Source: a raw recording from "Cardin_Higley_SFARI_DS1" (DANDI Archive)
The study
MeCP2 regulates gene expression; its loss causes Rett syndrome and its excess causes MECP2 duplication syndrome. The collection was made to compare large-scale neocortical activity in awake, head-fixed control, MeCP2 knock-down and MeCP2 overexpression mice.

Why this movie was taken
It is one recording of many, not chosen for what it shows. Male mouse 11, CRISPR MeCP2 knock-down; no stimulus is listed. Dorsal neocortex, both hemispheres from above, by widefield GCaMP imaging (470 nm excitation, 10 Hz); each pixel pools many cells. The authors corrected for blood flow, but changes along the midline and rear veins are likely residual blood signal, and mottling is noise. Left: fluorescence, fixed contrast, gamma 0.7. Right: dF/F against each pixel's mean in this clip, smoothed, -2.9% (black) to +5.6% (white), so grey levels are relative to this minute only. 200 frames, 0 to 59.7 s, each averaging 3 raw frames (about 0.3 s); every 4th image line used, enlarged by interpolation. No motion or bleaching correction was added. Scale not recorded; the view may be rotated or mirrored. Wheel speed (2 s means) is 0 until 32 s, then mostly 14 to 31 cm/s, with low values at 46 to 50 s and 58 to 60 s; face movement is also generally higher after 32 s.

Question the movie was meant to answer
How does pooled calcium signal vary over time and across the dorsal cortex in this mouse, and does it differ between rest and running?

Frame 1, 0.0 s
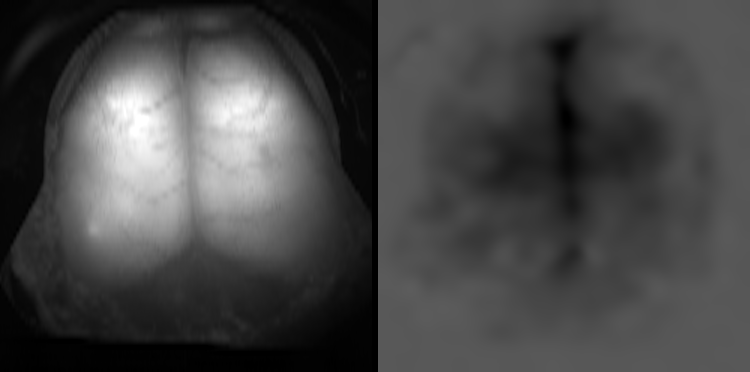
Both hemispheres of the dorsal neocortex are in a low-calcium state while the mouse sits still. dF/F lies slightly below its one-minute mean across much of the cortex, lowest in roughly matched patches on either side of the midline at mid-length, probably around the limb somatosensory and adjoining motor or parietal areas. Frontal cortex is closer to its mean. The strongest deficit follows the midline, over the superior sagittal sinus, so it probably reflects residual blood signal rather than silent neurons.

GCaMP brightens when spiking and synaptic input raise calcium, so each pixel sums many cell bodies, dendrites and axons, with the superficial layers likely weighted most. Raw fluorescence mostly shows indicator level, illumination and dark surface vessels; the dim tissue behind the cortex is probably midbrain or cerebellum.

In other work, callosal connections and shared thalamic input help the hemispheres fluctuate together, while acetylcholine and noradrenaline shift cortical state with arousal and locomotion. The recording asks how this activity changes when rest gives way to running in a mouse with reduced MeCP2, a chromatin-binding regulator of neuronal gene expression. One animal without a control cannot show what the knock-down itself does. Because the reference includes later running, this low start is relative, not absolute inactivity.

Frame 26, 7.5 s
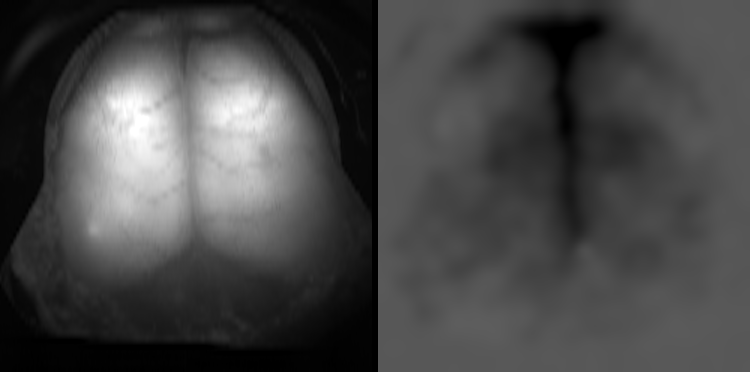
The resting cortex stays mostly in its low-calcium state, with no strong activation of either hemisphere. The paired mid-length patches come close to their one-minute mean during a brief, broad lift at 1.5 to 2.1 s, fall with the whole cortex to about -1.7% by 3.3 s, are lowest near 4.8 to 5.1 s and intermediate at 7.5 s. They are roughly matched across the midline and usually lower than posterior cortex, as shared thalamic, callosal or neuromodulatory input could produce, whereas the weaker mottling elsewhere keeps changing. With the wheel still, limb sensorimotor circuits probably receive little movement-related drive.

The largest change is probably vascular. The midline deficit is deep at its rear end by 0.6 to 1.2 s, fades by 1.5 to 2.1 s, returns from 2.7 s, broadens along its whole length at 5.1 s and shrinks again by 6.3 s; at 7.5 s it also fans out at the front. This shape fits the superior sagittal sinus and the veins meeting it at each end, so changing venous blood volume, incompletely corrected, is likelier than medial neurons falling silent. Sideways brain movement is unlikely, because the surface vessels show no measurable shift. Some of the patches' deepening at 3.3 and 5.1 s may be blood signal too.

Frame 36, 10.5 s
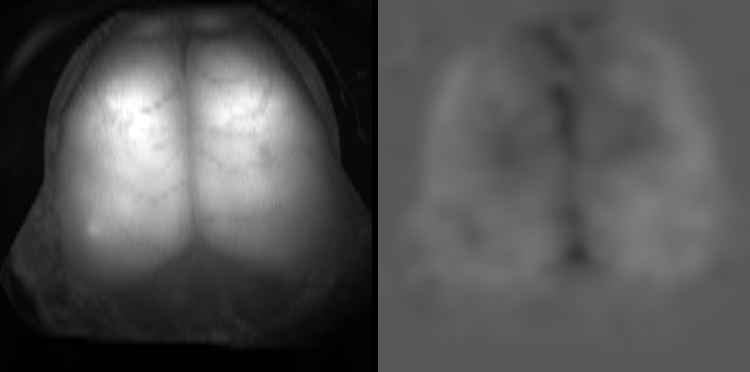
The resting cortex produces a brief, bilateral burst of calcium at its rear while its front stays low, so spontaneous activity is regional even with the wheel still. Frontal cortex in both hemispheres first sinks further below its mean at 8.1 to 8.7 s. By 9.0 s, matched posterior areas, probably visual and adjoining parietal cortex, have risen to about 1% above theirs, and they largely fade by 9.3 to 9.6 s. A rise within about 0.6 s fits synchronous neuronal input reported by GCaMP, perhaps coordinated by thalamic or callosal pathways; no stimulus is listed.

The probable limb sensorimotor patches climb almost as much, from about -1.6 to -0.3% between 8.4 and 9.0 s, so they share the event from a lower start although they do not stand out above their mean. Frontal cortex gains little.

Blood signal remains a competing contribution, because the deficit at the rear venous confluence deepens sharply with the burst and outlasts it at 9.6 s. By 10.5 s this deficit has shrunk, lateral and posterior cortex sit modestly above their mean, more so in one hemisphere posteriorly, and the limb patches have reached about theirs.

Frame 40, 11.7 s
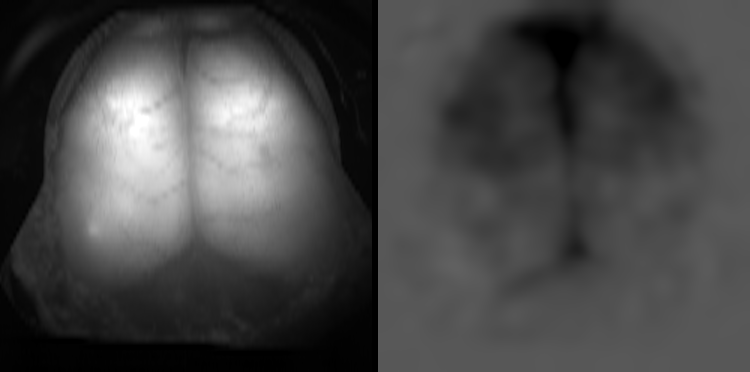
The resting cortex shifts its activity forward: anterolateral frontal areas of both hemispheres, probably motor and orofacial sensorimotor cortex, rise together to about 1.4% above their mean at 10.8 s, while the posterior rise fades. The frontal burst is mostly gone by 11.1 s. Such a brief, matched rise fits synchronous spiking and synaptic input linked by callosal or thalamic pathways; a small face or whisker movement could drive it with the wheel still, though the face trace is averaged over 2 s and too coarse to test this. The mid-length patches slip back below their mean instead, so this event spares the probable limb areas.

The front then swings the other way. The deficit at the frontal end of the midline broadens from 11.1 s and is very deep by 11.4 s, and by 11.7 s the anterolateral cortex that had just risen is below its mean, while posterior cortex stays closer to its own. Neurons may be entering a quieter phase, but the vein-shaped deficit, now also extending along a probable transverse sinus, suggests that increased blood volume, perhaps partly evoked by the burst, contributes.

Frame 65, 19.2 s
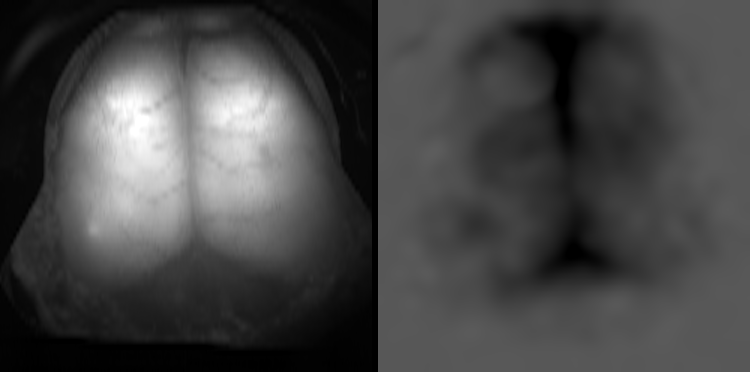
The resting cortex falls into a cortex-wide low, then recovers in stages, so large shared fluctuations occur without running. By 12.9 s the frontal deficit has extended through the mid-length patches into posterior and lateral cortex, and after wavering the low deepens from 13.8 s to its floor at 14.7 s, when cortex averages nearly 2% below its mean. Synchronous withdrawal of spiking and synaptic input, perhaps through lower thalamic or neuromodulatory drive, could produce this. At the floor, however, the whole superior sagittal sinus and the rear confluence are at the bottom of the display range, so raised blood volume probably deepens it.

Cortex has climbed markedly by 15.3 s, and anterolateral frontal cortex is slightly above its mean by 15.6 to 15.9 s. At 16.5 s a brief bilateral rise lifts mid-length and lateral cortex, including the probable limb patches, just above their means; posterior cortex leads by 16.8 s as the limb patches slip back. By 18.0 s the posterior rise is mainly in one hemisphere. At 18.6 to 18.9 s the anterolateral areas of both hemispheres rise while limb and posterior cortex are low, and by 19.2 s the limb patches are still low. Activity therefore alternates between rear and front at rest.

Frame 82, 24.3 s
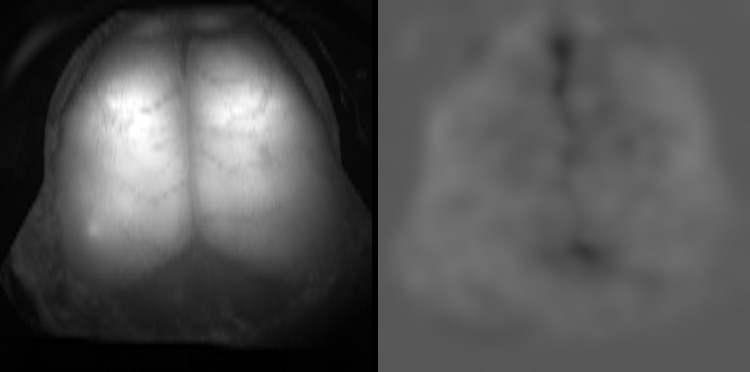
The resting cortex alternates between lateral and posterior activity, then settles at a more even, higher calcium level with the wheel still. After partly recovering at 20.1 s, both hemispheres show an anterolateral rise at 21.6 s, probably in orofacial or whisker sensorimotor cortex, stronger in one hemisphere. Frontal and mid-length cortex are low again at 22.5 s, and at 23.1 s a matched band behind the limb patches, probably parietal and adjoining sensory cortex, rises within 0.3 s and persists through 23.7 s. Shared thalamic or callosal input could synchronise these regions. The limb patches' territory rises slightly above its mean with this band while the front stays low.

The rear venous deficit is deep at 21.0 to 21.6 s, shrinks briefly, and is deep again by 22.8 s, just before the band appears, so it does not simply mirror it. By 24.3 s it has nearly vanished, and most cortex, including the previously low limb patches, is at or slightly above its mean. An arousal-related neuromodulatory shift could lift the whole cortex, but the even rise reaching the cortical margins, together with the fading sinus signal, also fits a fall in blood volume.

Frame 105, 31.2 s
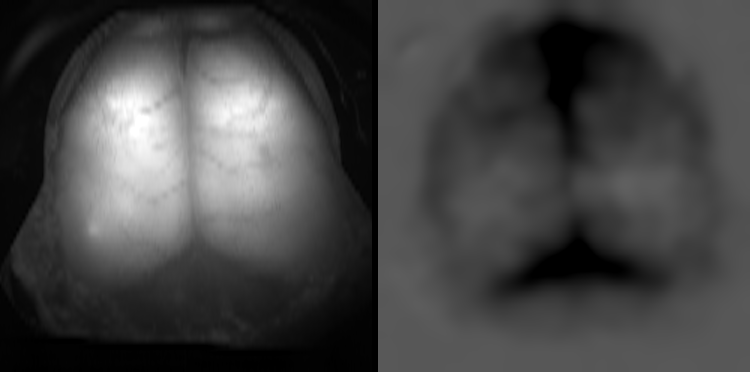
The resting cortex produces its broadest activation so far, then drops into a strongly vascular-looking low just before running. Lateral and posterior cortex of both hemispheres are raised together at 24.9 s; the rise then shrinks to lateral cortex by 25.5 s, with a focus in one hemisphere, and weakens by 26.1 to 26.7 s. At 27.3 s mid-length and posterior cortex in both hemispheres rise together, to about 1.5 and 2.2%, while the front stays near its mean. The probable limb sensorimotor patches join, so their earlier lows were not fixed. Such a matched, regional rise fits synchronous spiking and synaptic input. The rear sinus deficit eases into this peak and deepens only at 27.6 s, as the rise subsides, so the two do not run in step.

By 28.8 s the rise is nearly uniform, reaching the front and the tissue behind the cortex as the midline deficit almost vanishes, so lower blood volume probably contributes.

The rise is gone by 30.0 s. At 31.2 s the sinus deficits are very deep and frontal and lateral cortex are low, while a parietal band, clearer in one hemisphere, stays near its mean. Arousal-related vasodilation before running is possible; neuronal quieting cannot be separated from it.

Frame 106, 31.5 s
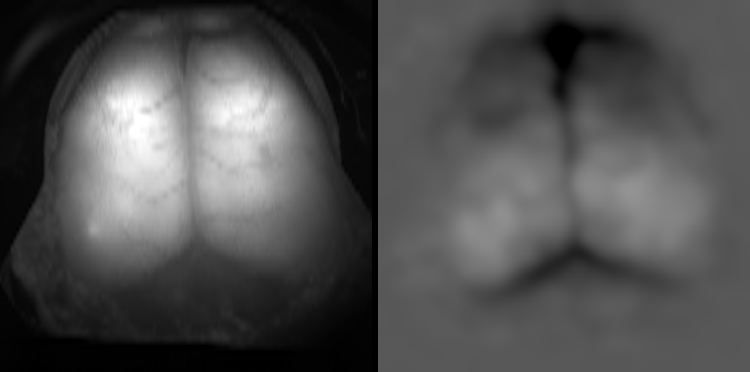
Posterior and parietal cortex of both hemispheres rise to about 1.4% above their mean within about 0.3 s, while frontal cortex stays low, so the cortex becomes strongly divided front to back just before the wheel record leaves zero. The rise is bilateral but not mirror-matched: it peaks posterolaterally in one hemisphere, probably in visual cortex, and in a more parietal-to-lateral zone in the other. Synchronous spiking and synaptic input fit this speed. In other work, cholinergic and noradrenergic axons become active before walking begins (PMC10238096), so arousal could prepare such a rise, but 2 s wheel averages cannot time movement onset here.

The rear venous deficit shrinks to thin arms along the probable transverse sinuses, and the cortical margins recover too. So abrupt a reversal makes slow vasodilation a weaker explanation for the 31.2 s low. The surface vessels show no measurable sideways shift, so a quick venous pressure change, perhaps from body bracing, is likelier than brain displacement. Its release probably contributes to the rise. The frontal sinus deficit remains deep.

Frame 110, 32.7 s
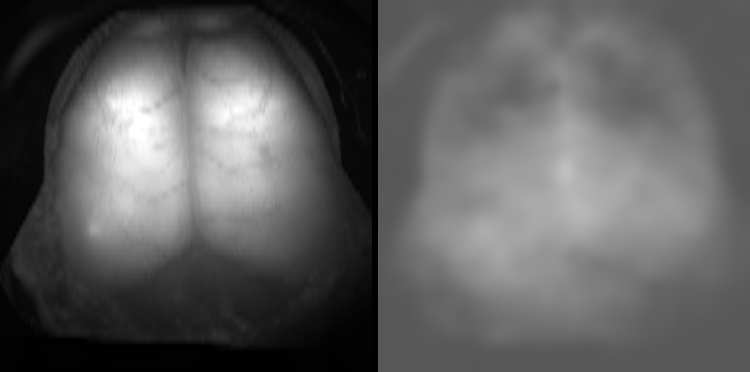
The cortex shifts from a brief posterior burst to a broad high as the wheel record leaves zero. The posterior and parietal rise has mostly faded by 31.8 s, and at 32.1 s both hemispheres are nearly level, close to their mean. By 32.4 s a second rise spans posterior and medial cortex, and by 32.7 s it reaches the lateral margins, while paired frontal patches, probably motor cortex, stay nearer their mean. In other work, cholinergic and noradrenergic axons become more active around walking (PMC10238096) and primary visual cortex depolarizes at running onset (PMC5883328), which could produce this pattern.

A non-neuronal share is probably large. The frontal sinus deficit, still deep at 31.8 s, vanishes by 32.4 to 32.7 s, and the midline then reverses to become locally raised, as expected if blood volume in the sinus falls. Tissue behind the cortex brightens too. A faint rim outside the brain brightens in step with the cortex, as fluorescence scattered from it would, and so is not evidence that the head moved. The rise fits running onset, but 2 s wheel averages cannot order the two.

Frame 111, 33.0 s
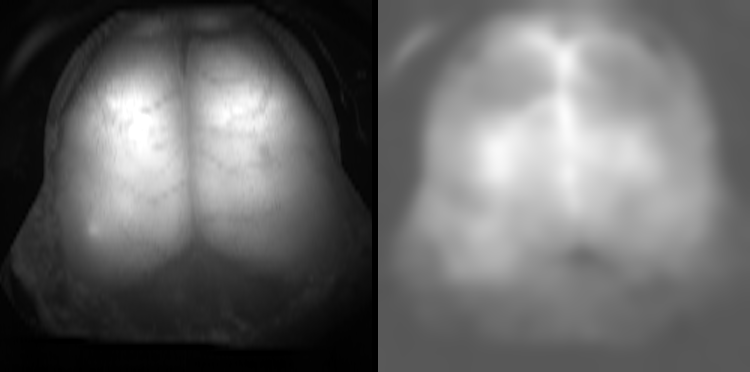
The cortex switches strongly into a high-calcium state in about 0.3 s, and the probable limb somatosensory areas now lead it. Paired mid-length patches, in about the territory that was often low at rest, rise from about 1.7 to between 3.8 and 4.7%, well above the surrounding cortex and more strongly in one hemisphere. Their bilateral, focal shape does not follow the sinus, so a neuronal contribution is likely: as the paws begin to drive the wheel, touch, proprioception and motor-related input would converge there. In other work, limb somatosensory cortex distinguishes running from rest better than other dorsal areas (PMC10986998). Frontal patches, probably motor cortex, also climb above their mean but remain the lowest part of the rise, and posterior cortex changes less.

The superior sagittal sinus brightens sharply along most of its length and forks at its front. Falling venous volume fits, since in other mice haemoglobin in draining veins at the sagittal sinus drops early in running (PMC11931294); less blood absorbs less light and brightens the overlying signal. The rear confluence lags near its lower level. Reduced blood absorption probably inflates the general lift too, though it less easily explains the focal patches.

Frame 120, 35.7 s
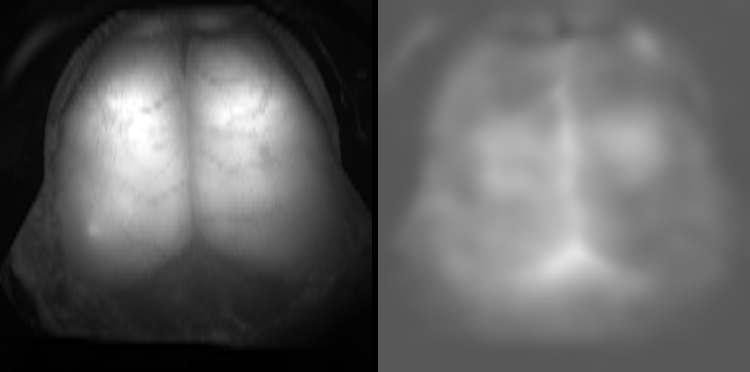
The cortex peaks soon after the wheel record leaves zero, then relaxes over about two seconds to a lower but still clearly raised level, as expected of a running-onset transient. By 33.6 s both hemispheres are well above their mean, and the probable limb somatosensory patches reach the top of the display range, so their true peak may be higher. The lead passes to the hemisphere that was weaker at 33.0 s and stays there through 35.4 s. Frontal and posterior cortex rise less, so paw touch, proprioception and motor-related input probably add to a broader arousal signal.

Calcium declines gradually from 34.2 s, without a sudden break. At 35.7 s the limb patches are at about 2.8%, half the display-limited peak and above any level they reached at rest, while the wheel averages still indicate running. The peak therefore marks onset, with sensory adaptation or a fading neuromodulatory surge probably behind its decline, and continuing paw input could sustain the rest.

The superior sagittal sinus brightens and fades with the patches, so lower venous blood volume probably inflates the peak. The rear confluence jumps from a local dip to a strong excess within 0.3 s at 35.7 s, too abruptly for a neuronal reading.

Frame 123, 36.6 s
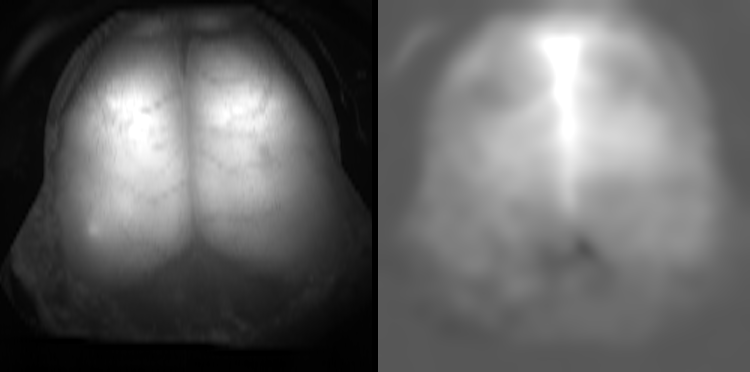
The running cortex holds a high plateau, and the probable limb somatosensory areas stay near 3% above their mean in both hemispheres throughout. Continuing paw touch, proprioception and motor-related input could sustain this after the onset burst. The patches contrast less with their surroundings by 36.3 s, because frontal cortex is climbing, and at 36.6 s the broader lift is stronger in one hemisphere. Paired anterolateral frontal patches, probably motor cortex, are also raised but remain below the limb areas.

The large event is along the sinus and probably not neuronal. The rear confluence peaks at 36.0 s and loses most of its excess by 36.3 s as the frontal end rises; by 36.6 s the front saturates and the rear is back near its mean, darker than the cortex beside it. This see-saw within 0.6 s has no matching sideways shift of the surface vessels, so venous blood or pressure moving along the sinus is likelier than brain displacement, although slight tilt out of the image plane cannot be excluded. The simultaneous medial frontal lift and posterior dimming near the confluence are therefore suspect, whereas the lateral limb patches persist through the reversal.

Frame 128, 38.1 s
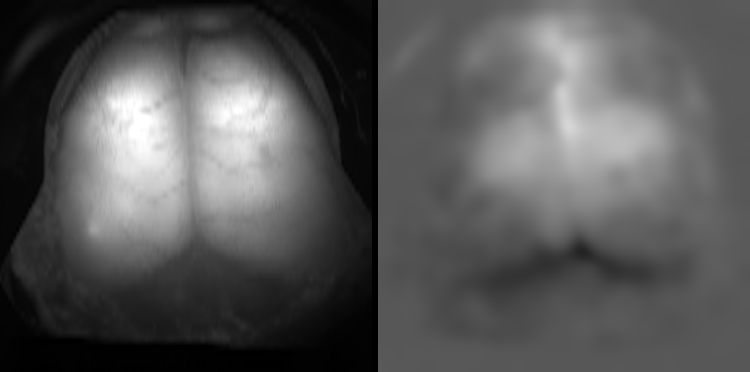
The running cortex produces a second broad surge, then narrows its activity to the probable limb somatosensory areas. Both hemispheres rise within 0.3 s at 36.9 s, and cortex and limb patches peak together at 37.2 s, the patches at about 4.4 and 5.0%. The general lift then falls faster: at 38.1 s the limb patches are still raised by 2 to 3%, while anterolateral frontal, lateral and posterior cortex have returned to near their mean. Paw touch, proprioception and motor-related input during continued running probably sustain the patches, whereas a brief arousal signal could have lifted the rest.

Lower venous blood volume probably inflates the surge, because the superior sagittal sinus widens with it. By 38.1 s the front of the sinus has lost part of its excess but stays clearly raised, while a rear deficit spreads along the probable transverse sinuses. Venous volume refilling after the surge could do both, so the posterior fall is not clearly neuronal. The limb patches outlast the surge, but the middle of the sinus beside them also stays raised, so this supports their neuronal reading only moderately.

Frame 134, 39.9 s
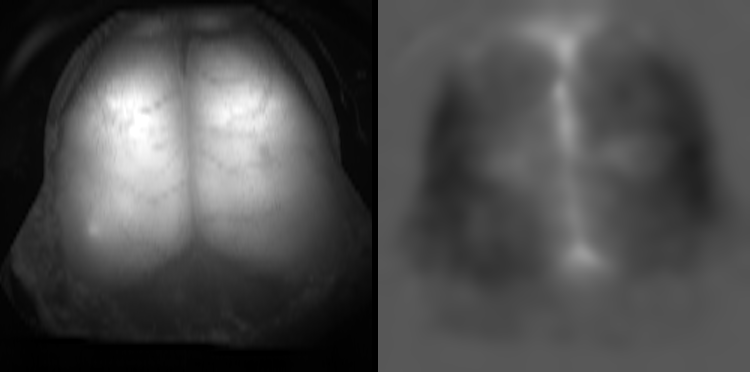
The running cortex loses its high and falls into a bilateral low, so locomotion does not hold pooled calcium up continuously. The limb patches weaken by 38.4 s, and a modest, broad rise returns at 39.0 s. By 39.6 s the lateral margins have dropped below their mean, and by 39.9 s they are very low while most remaining cortex is modestly low. The probable limb somatosensory areas shrink to small foci near their mean, still above the cortex behind and beside them, as residual paw-related input could produce. In other work, whisker and lateral visual cortex hyperpolarize during running while limb sensorimotor cortex depolarizes (PMC5883328), so a real neuronal difference is plausible. The low follows the cortical edges, however, so delayed vasodilation could contribute.

The superior sagittal sinus peaks at 39.0 s and falls as the cortex falls, by about as much as the limb areas beside it, but from a higher level, so it stays raised. A shared blood signal could therefore explain part of the decline along the midline, though not its greater depth at the lateral margins. The rear deficit had largely vanished by 38.4 s.

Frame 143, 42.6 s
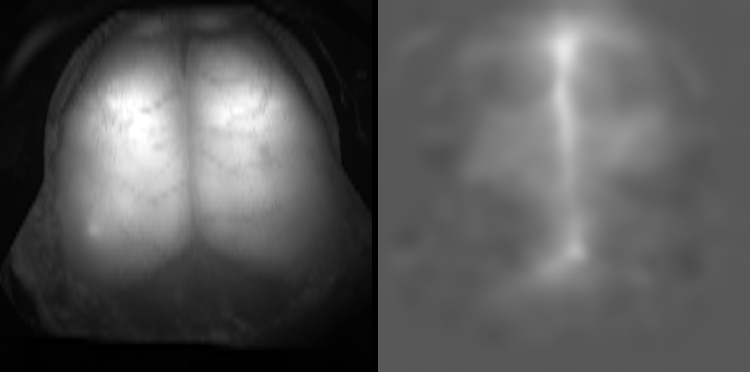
The running cortex swings from low to near its mean, back to a deeper low, and then recovers with the probable limb somatosensory areas leading again. The first low eases by 40.8 s, but by 41.4 s most cortex is well below its mean, especially in front and in one hemisphere, and the limb patches no longer stand out. That hemisphere also recovers later, its limb and lateral parts still low at 42.0 s. By 42.6 s both limb patches are raised by about 1.5% while lateral and posterior cortex is near its mean, so paw touch, proprioception and motor-related input probably regain their lead. Their loss at 41.4 s shows that this regional lead is intermittent during running.

The 41.4 s low is only partly interpretable as neuronal quieting: sharp deficits follow the frontal and one lateral brain edge. The surface vessels show no measurable sideways shift, so changing blood in marginal vessels or slight tilt out of the image plane is likelier than displacement. The rear confluence saturates at 40.8 s and stays raised as the frontal sinus excess disappears and returns, which also fits shifting venous blood.

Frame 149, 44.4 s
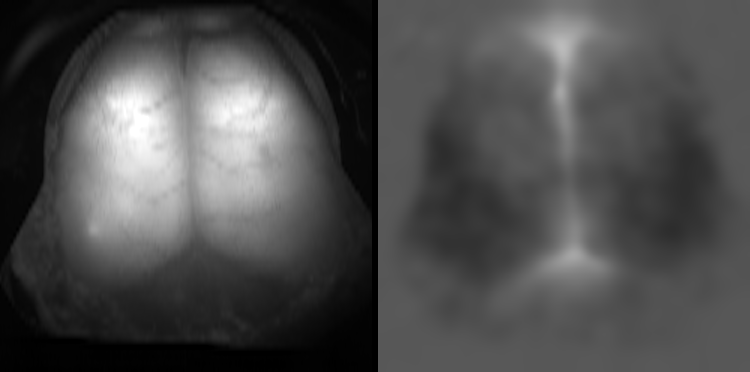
The running cortex moves its limb-area activity between hemispheres and toward the midline, then falls into another bilateral lateral and posterior low. At 42.9 s one hemisphere's limb patch strengthens while the other hemisphere's lateral margin dips. By 43.8 s smaller paired patches lie closer to the midline and further back, possibly in hindlimb or trunk somatosensory cortex, with the lead now in the other hemisphere. Changing posture or gait could shift sensory input this way, although 0.3 s averages probably blur individual strides.

The decline is staggered: one lateral cortex weakens from 43.5 s, and by 44.4 s both are well below their mean along with posterior cortex. The limb patches have faded to slightly below their mean, though still above the cortex beside and behind them. This resembles the 39.9 s low and fits a loss of shared sensory or arousal drive, or the suppression that running brings to whisker and lateral visual cortex in other work (PMC5883328), but delayed vasodilation could produce it too. The sinus excess eases at the front from 43.8 s and at the rear by 44.4 s, so it falls alongside the cortex and blood signal may share in the decline.

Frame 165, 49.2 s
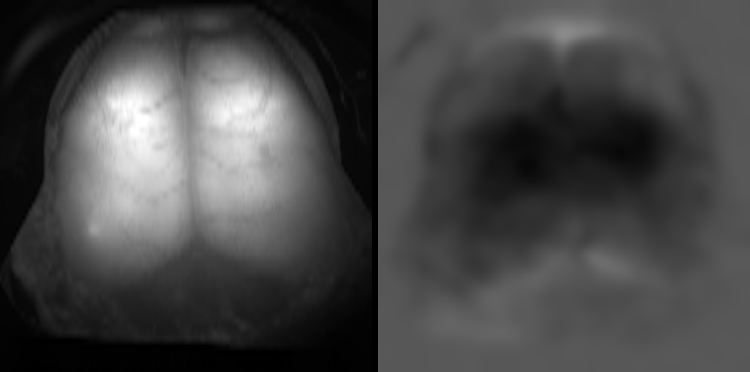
The probable limb somatosensory areas drop to their lowest calcium levels so far as the wheel record falls to low speeds. The previous lateral and posterior low still holds at 45.3 s; one hemisphere's limb patch rises slightly above its mean at 45.9 s, and most cortex is back near its mean by 46.5 s. Both limb areas then fall sharply, to about -2.4% by 47.1 s, and reach the bottom of the display range by 47.7 s; posterior cortex of one hemisphere also falls to about -2%, while frontal cortex stays closer to its mean. Losing paw touch, proprioception and motor-related drive would explain this bilateral, largely focal fall, and supports the idea that running supplied the earlier rises.

The patches are lower than at any moment of the initial rest, so inhibition or adaptation after running may add to withdrawn input. Incompletely corrected blood could also darken these areas: the two ends of the sinus stay raised, but its middle, beside the patches, falls below its mean with them. The focal shape therefore does not prove a neuronal cause.

At 48.3 s the low is concentrated in compact foci; by 49.2 s these merge across the midline, so quieting or blood signal now involves medial cortex.

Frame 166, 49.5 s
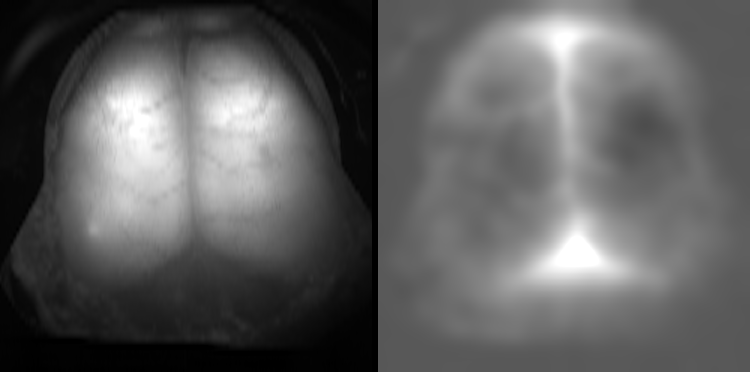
The cortex leaves its low within about 0.3 s. Frontal, medial, lateral and posterior cortex of both hemispheres rise to slightly above their mean. The probable limb somatosensory patches gain at least as much, about 2.4 to 2.9 points, but because they start deepest they reach only about their mean, one hemisphere lower, and remain locally darker than their surroundings. They therefore share fully in the rise without yet regaining the lead they had at 33.0 s. An arousal signal preceding faster running could lift the whole cortex, and renewed paw drive could already be adding to the limb areas, but 2 s wheel averages cannot time this.

Much of the jump is probably not neuronal. The superior sagittal sinus brightens along its whole length, its rear confluence saturates with arms along the probable transverse sinuses, and the cortical margins rise too. The surface vessels show no measurable sideways shift, so a quick fall in venous blood volume or a pressure change during bracing fits better than brain displacement. So quick a reversal weakens slow vasodilation as the main cause of the preceding low, and makes its spread across the midline at 49.2 s less likely to be neuronal quieting.

